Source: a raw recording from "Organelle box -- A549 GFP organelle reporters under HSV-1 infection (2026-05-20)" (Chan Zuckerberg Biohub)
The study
Live A549 human lung adenocarcinoma cells, each well carrying one GFP-tagged organelle marker, are left uninfected or infected with mCherry-tagged herpes simplex virus 1 at MOI 3 and imaged on a spinning-disk confocal.

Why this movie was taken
It is one of 9 uninfected control fields for the LAMP1 marker, for comparison with 15 infected fields (well B3). No virus was added here. Top left: GFP-LAMP1 (lysosome marker), a maximum projection that may not span the cells' whole depth. Top right: label-free phase reconstructed from brightfield, one plane. Bottom left: the viral mCherry channel, one plane. Bottom right: Hoechst (DNA), one plane. There are 8 frames, at 0, 3, 6, 9, 12, 15, 18 and 21 h after virus was added to the infected wells; scale 0.349 µm per pixel. Cells can move, divide or detach unseen between frames. Fluorescence is reduced in size, with gamma 0.7 and fixed contrast; the brightest parts can saturate. Bleaching, drift and focus are uncorrected. Fields of one well may overlap and are not independent replicates. The recording was not chosen for what it shows and may be uneventful.

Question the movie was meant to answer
Without virus, what do the LAMP1 signal, cell shape and number, nuclei and mCherry channel look like over 21 h, and does anything change?

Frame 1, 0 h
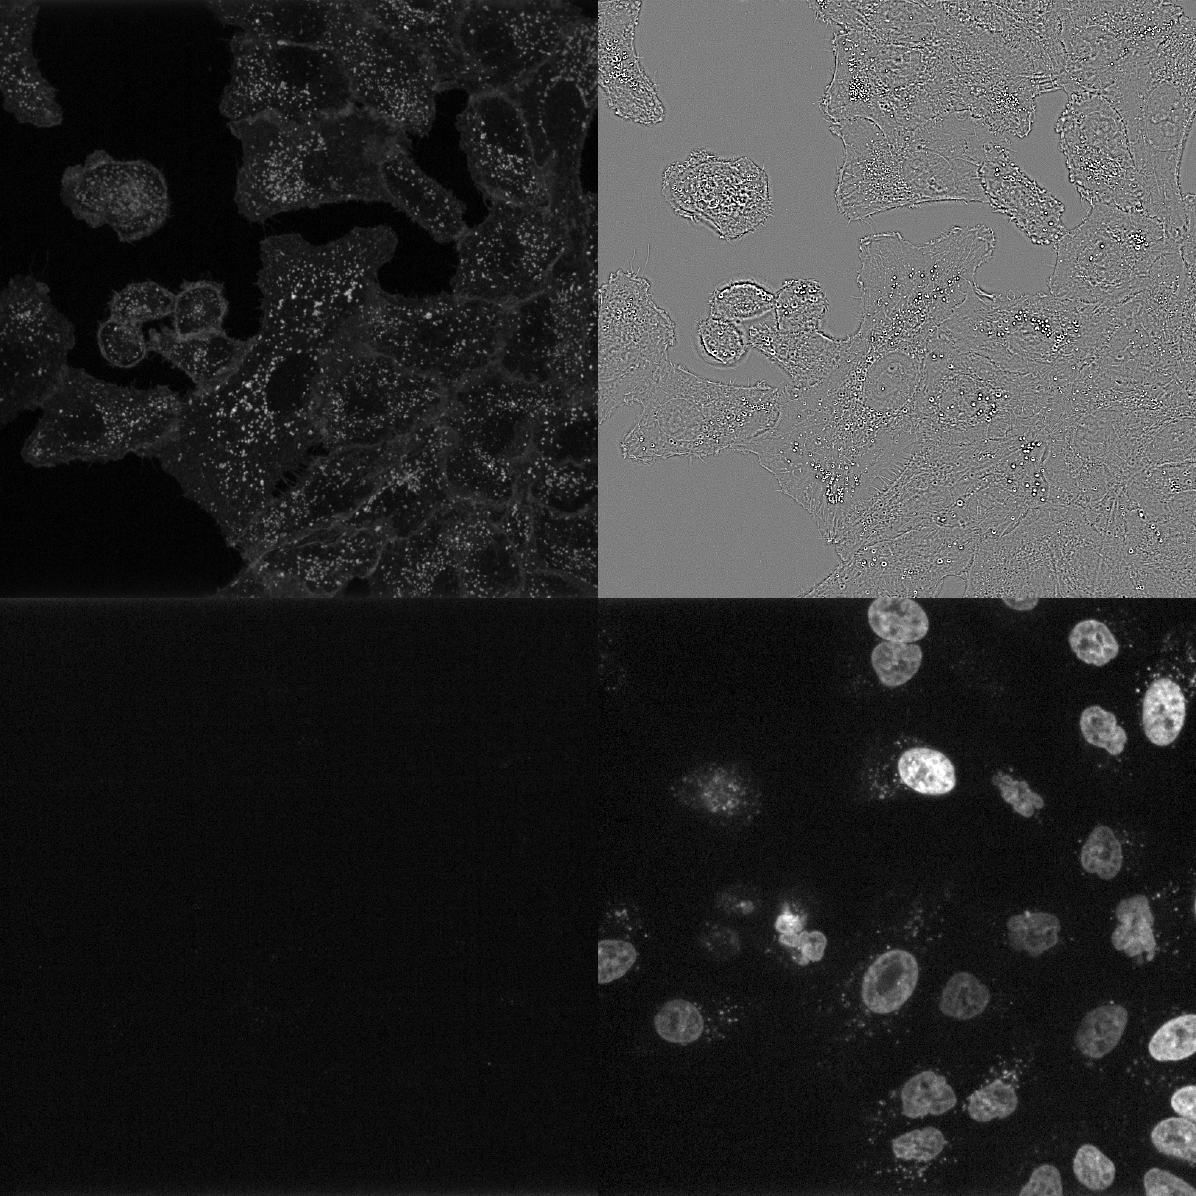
These uninfected A549 cells are running their ordinary degradative traffic: endosomes and autophagosomes deliver cargo to acidic lysosomes, whose limiting membrane carries the glycoprotein LAMP1. LAMP1 reaches lysosomes from the Golgi, partly via the plasma membrane, and microtubule motors set where the organelles sit. In this control, GFP-LAMP1 marks many separate puncta spread through each cytoplasm and excluded from nuclei, with a weaker signal along cell edges that probably reflects a surface pool. One large, flat cell at the island's free margin carries coarser puncta, so lysosome load already differs between neighbours.

The cells form a mostly cohesive epithelial sheet bordering bare substrate, about a quarter of the field, leaving room to spread or divide. Refractile granules, probably lipid droplets, crowd some cytoplasms. A small cluster beside the sheet and one isolated cell are rounder and thicker; the cluster's compact, lobed, bright DNA could mean stress, early death or recent division, but one frame cannot decide.

Most nuclei are in interphase, several of them lobed, with no clear mitotic figure. Most of the faint Hoechst specks around nuclei sit on LAMP1 puncta (about 87%, against about 23% at nearby offset positions), so they are probably dye trapped in lysosomes rather than mitochondrial DNA. The viral mCherry channel is essentially empty, as expected. The test is which later changes arise without HSV-1.

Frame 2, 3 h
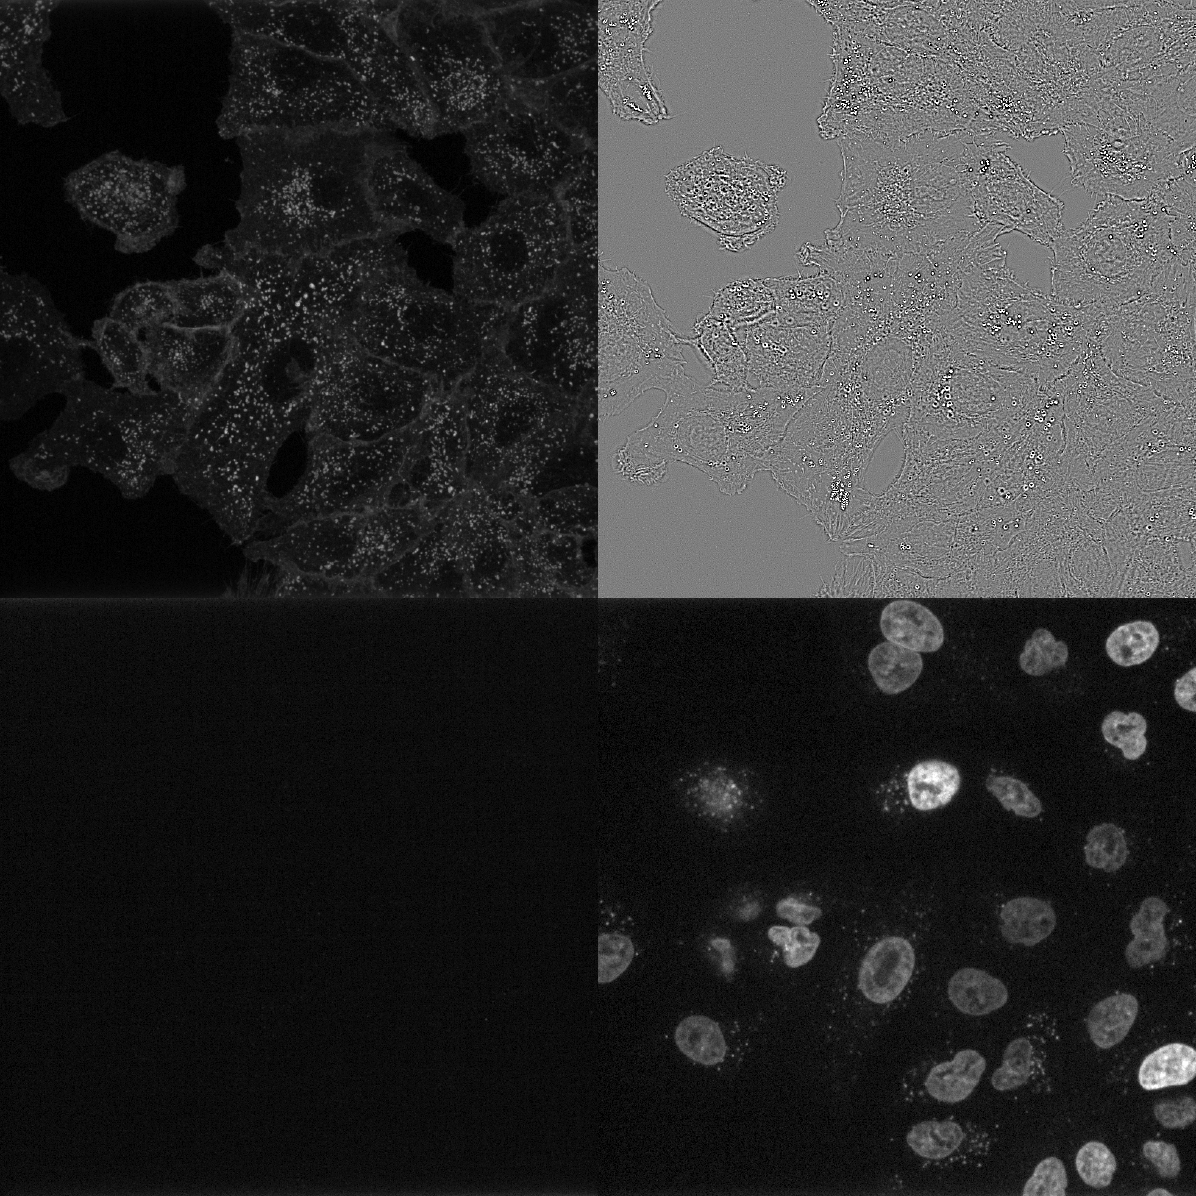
The cells are spreading and closing gaps, as expected of adherent epithelial cells with free edges: actin-driven lamellae probably push forward until neighbours meet and form contacts. Bare substrate falls from about 27% to 23% of the field. The cleft between the upper cells and the large flat cell is now mostly bridged, although a new slit has opened along that cell's lower side, so contacts are also being pulled apart.

The small cluster has flattened and joined the sheet, and its compact DNA has resolved into separate, lobed nuclei. This makes the earlier suggestion of early death unlikely; those cells were more probably still attaching, temporarily rounded or newly divided. Several crumpled nuclei elsewhere have become smoother and broader, probably because spreading cells flatten them. The isolated cell remains thick.

GFP-LAMP1 stays punctate, with a tight juxtanuclear group in the cell with the very bright nucleus at the sheet's free margin; a nucleus at the field's edge is at least as bright. Hoechst specks lie on the same organelles, as before. The LAMP1 puncta are already slightly dimmer than at 0 h, with no virus present. No mitotic figure is visible, and mCherry remains empty, so this remodelling requires no virus.

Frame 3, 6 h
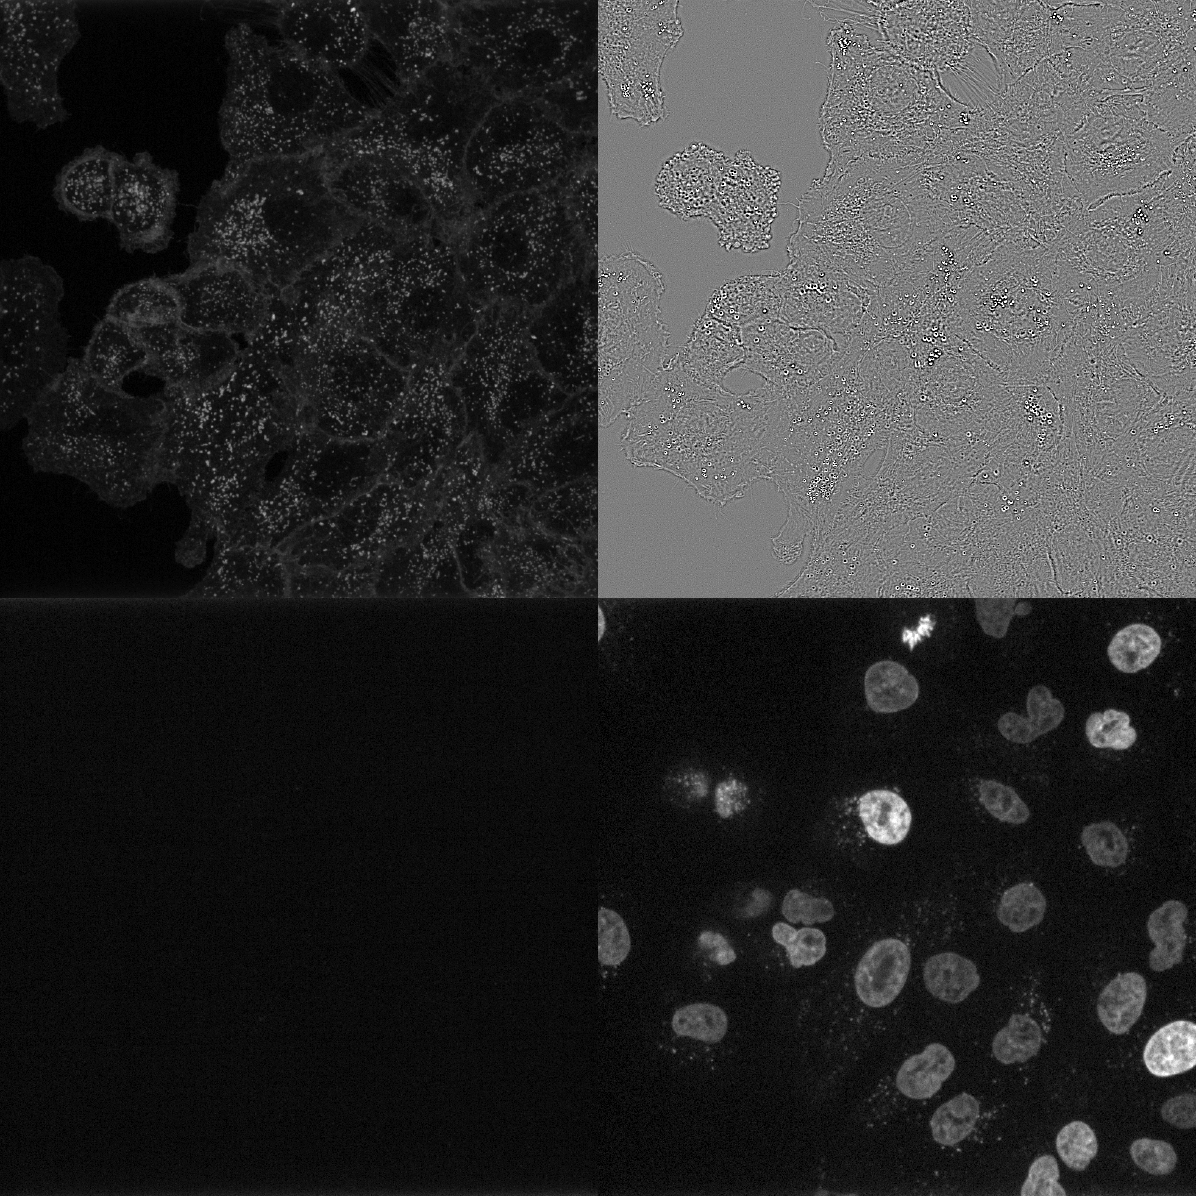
The sheet is now proliferating as well as spreading. At its upper edge, one cell has reached about metaphase: its chromosomes form a compact, very bright, uneven plate where the upper of two touching interphase nuclei lay at 3 h. The cell has rounded, and fine strands cross the gap beside it. These are probably retraction fibres, which keep a rounding cell tethered after its focal adhesions are dismantled at mitotic entry, as in other cultured cells (PMC9106588). Its LAMP1 puncta remain separate, so lysosomes are still discrete organelles in mitosis.

The isolated cell is now a pair, with two DNA masses and a LAMP1-outlined boundary between them. It most likely divided unseen, although its thickness leaves the nuclei out of focus and a hidden second cell cannot be ruled out.

Elsewhere, spreading has closed the two upper-right gaps and narrowed the slit beside the large cell, while a small hole has opened below the cluster. The juxtanuclear LAMP1 group persists on the same side of the very bright free-margin nucleus as at 3 h. mCherry remains empty.

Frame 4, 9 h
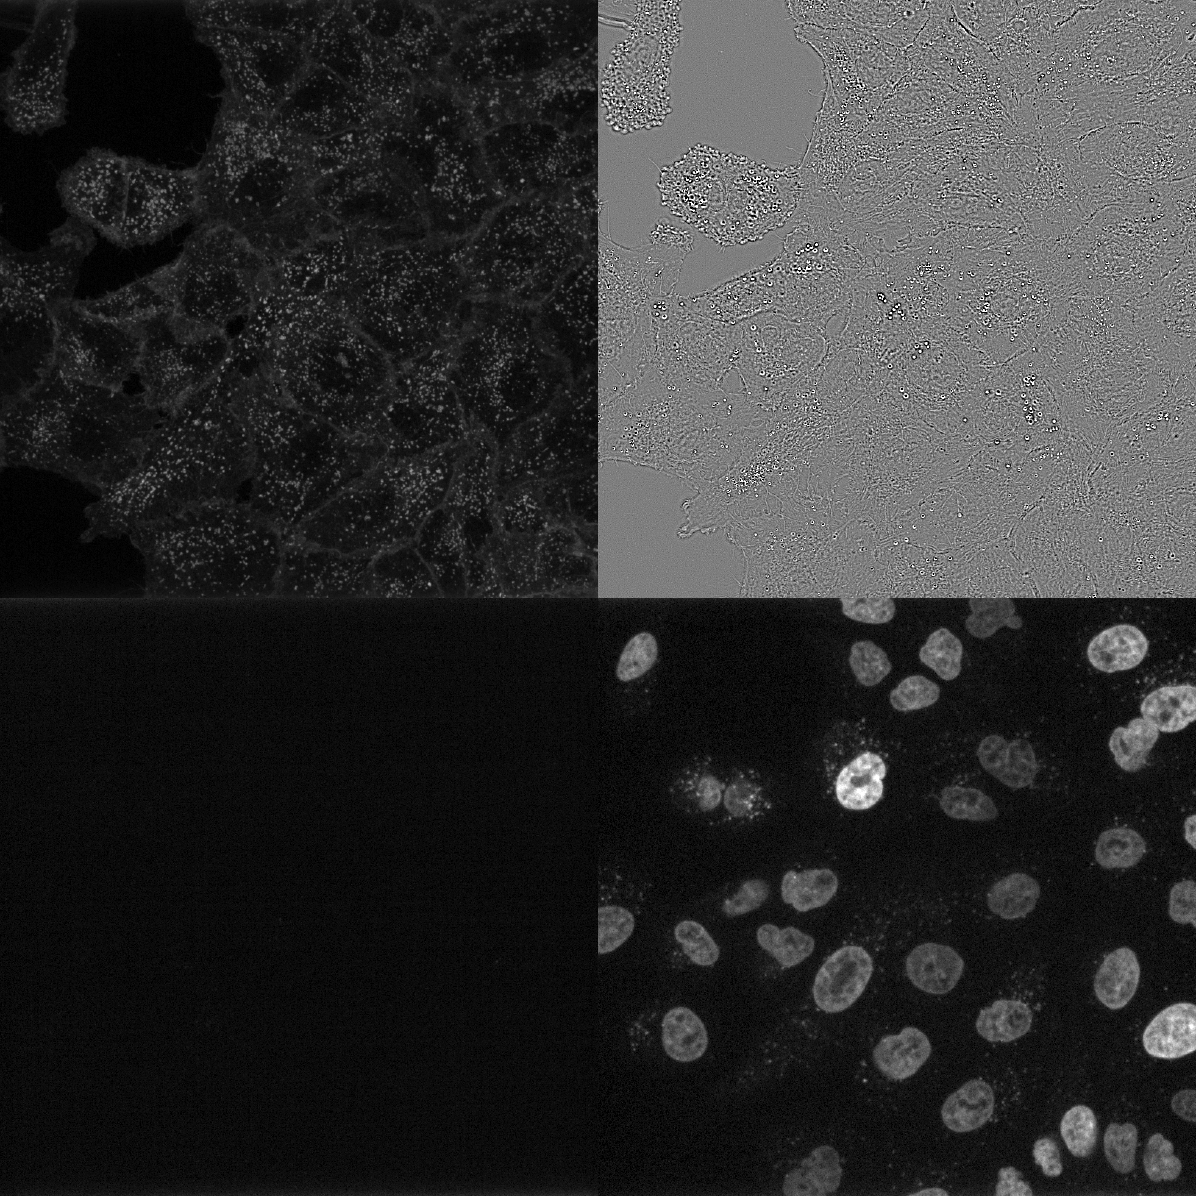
The sheet is migrating collectively into free space while it keeps proliferating. Two nuclei near the open margin, the very bright one and that of the large flat cell, have shifted outward by about 14 µm in 3 h, while several deep inside moved only about 5 µm, which fits crawling better than stage drift. The large flat cell's margin has met the cell on the opposite side, closing the channel between them. Its front has advanced onto bare substrate behind a short, thin protrusion, and its coarse LAMP1 puncta have gathered behind that front. The isolated pair has flattened and now touches the sheet. Its two nuclei are distinct across a LAMP1-outlined boundary, as expected of two daughters, although this alone does not prove that they came from one cell.

The metaphase plate is gone, and so is the large interphase nucleus beside it (about 290 µm²). In their place lie three smaller interphase nuclei (about 165–195 µm²), with a fourth cut by the field edge. The mitotic cell has therefore most likely divided and respread, and its neighbour probably divided unseen too, although daughters cannot be paired with certainty. A group of small nuclei at the lower margin hints at another unseen division.

The LAMP1 group and Hoechst specks beside the brightest nucleus now lie on a different side of it; the lysosomes probably follow a reorienting microtubule-organising centre. mCherry remains empty.

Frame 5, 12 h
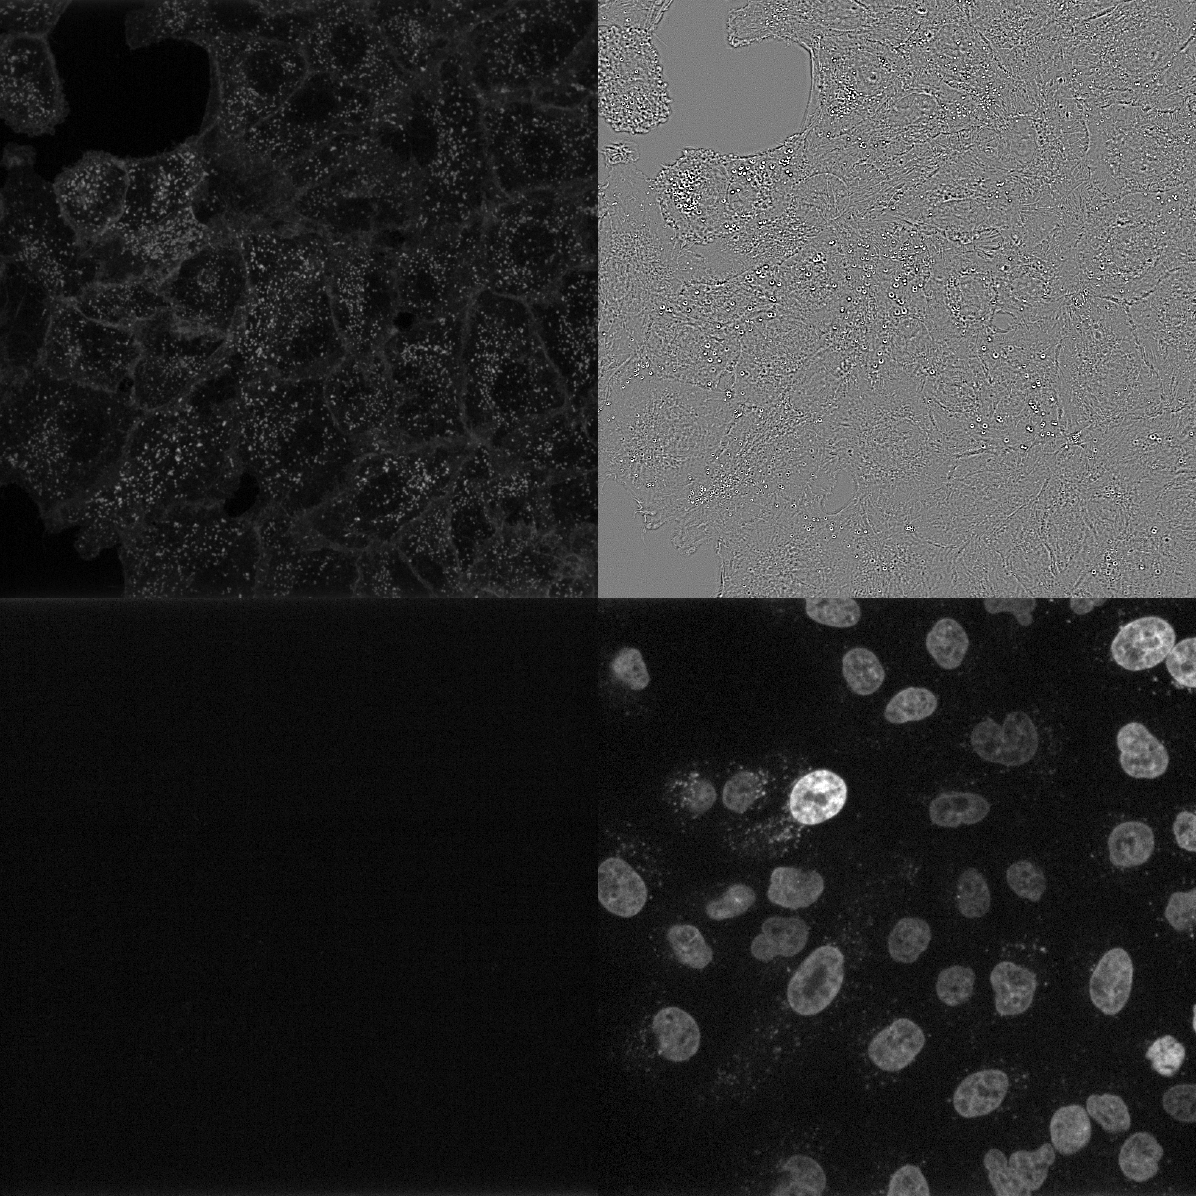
The sheet is still dividing while it closes around the bare substrate. In its interior, two large round nuclei have each been replaced by two close, smaller ones, most likely the daughters of two divisions completed unseen within 3 h. LAMP1 puncta fill the cytoplasm around all four, fitting a model in which lysosomes are shared out as discrete organelles. Near the edge of the field, a large bright nucleus has given way to a small, lumpy, bright one. It could be a newly formed daughter with its sister at the field edge, although early apoptosis would look similar.

The cell with the brightest nucleus has moved toward the former isolated pair, filling the pocket there. Its lysosomes and Hoechst specks now lie toward the pair, suggesting that the organelle cluster turns with cell polarity. A lamella extends across the upper bay, whose smooth concave rim may be under actomyosin tension. Meanwhile, a hole lower in the sheet has widened, so contacts still yield. mCherry remains empty.

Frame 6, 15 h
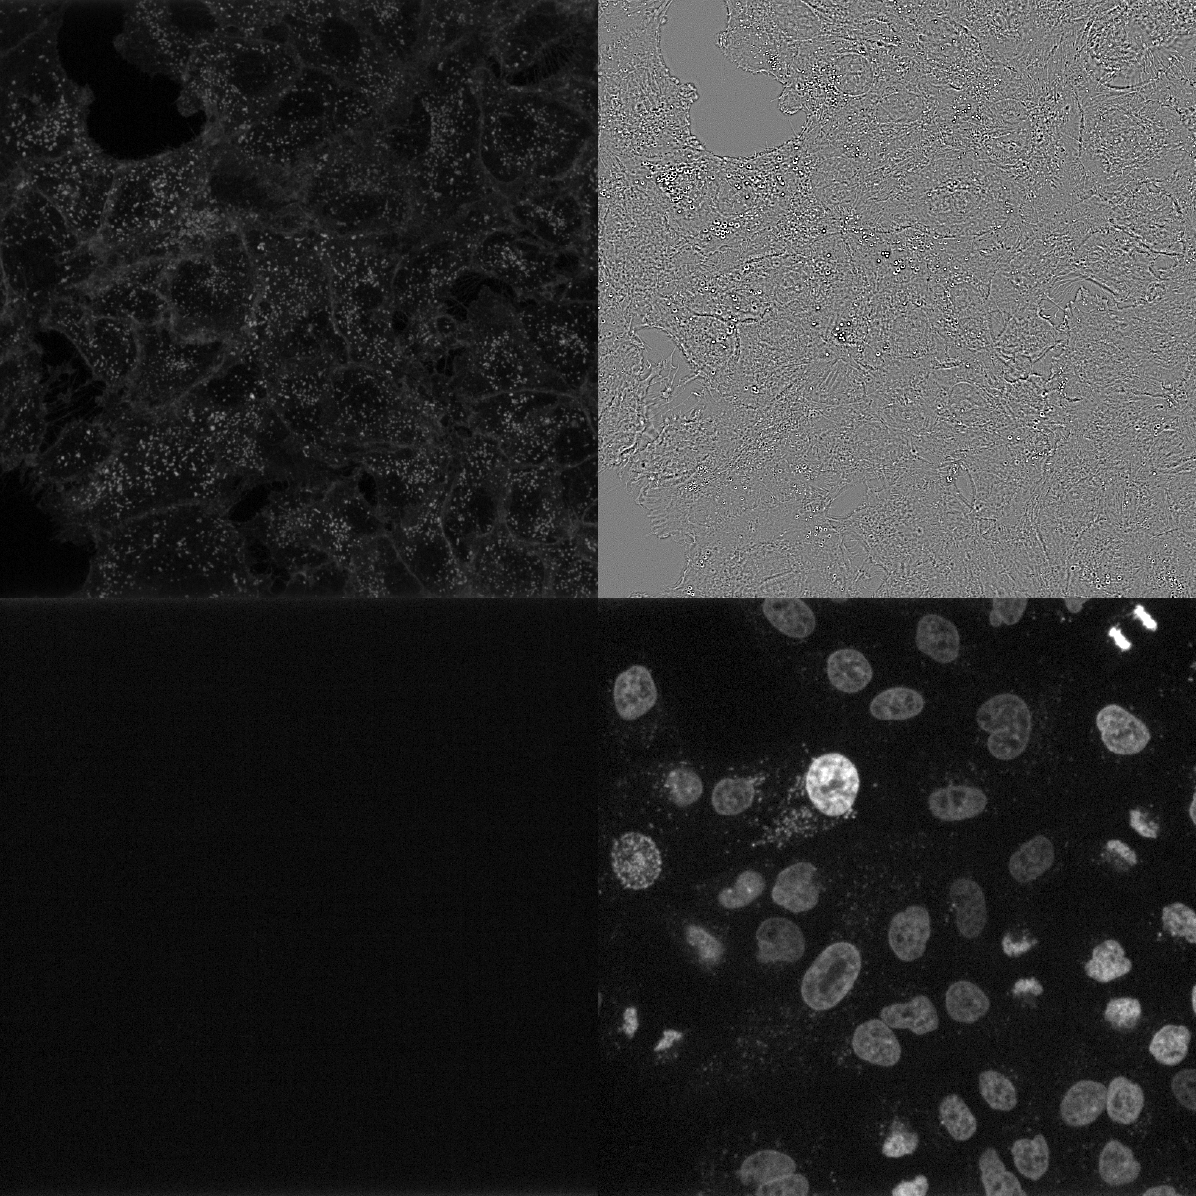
The sheet has entered a burst of division, with several stages caught at once. The large bright nucleus near the upper corner has become two parallel chromosome plates, an anaphase in which spindle forces have separated the sister chromatids. At least four other interphase nuclei have been replaced by facing pairs of small, compact masses, consistent with telophase or newborn daughters. A nucleus at the opposite edge has turned granular, probably chromatin condensing in prophase. This clustering may reflect partial synchrony from plating, or chance.

Strand-crossed gaps have opened beside several dividing cells, probably because mitotic rounding pulls margins inward and leaves retraction fibres. Division therefore reopens the sheet locally, while spreading narrows the upper bay, where the thick, granular cell has flattened and joined its neighbours.

The lumpy nucleus I thought might be apoptotic is now smoother, favouring a newborn daughter. LAMP1 remains punctate and mCherry empty, so these compact nuclei and gaps arise without virus.

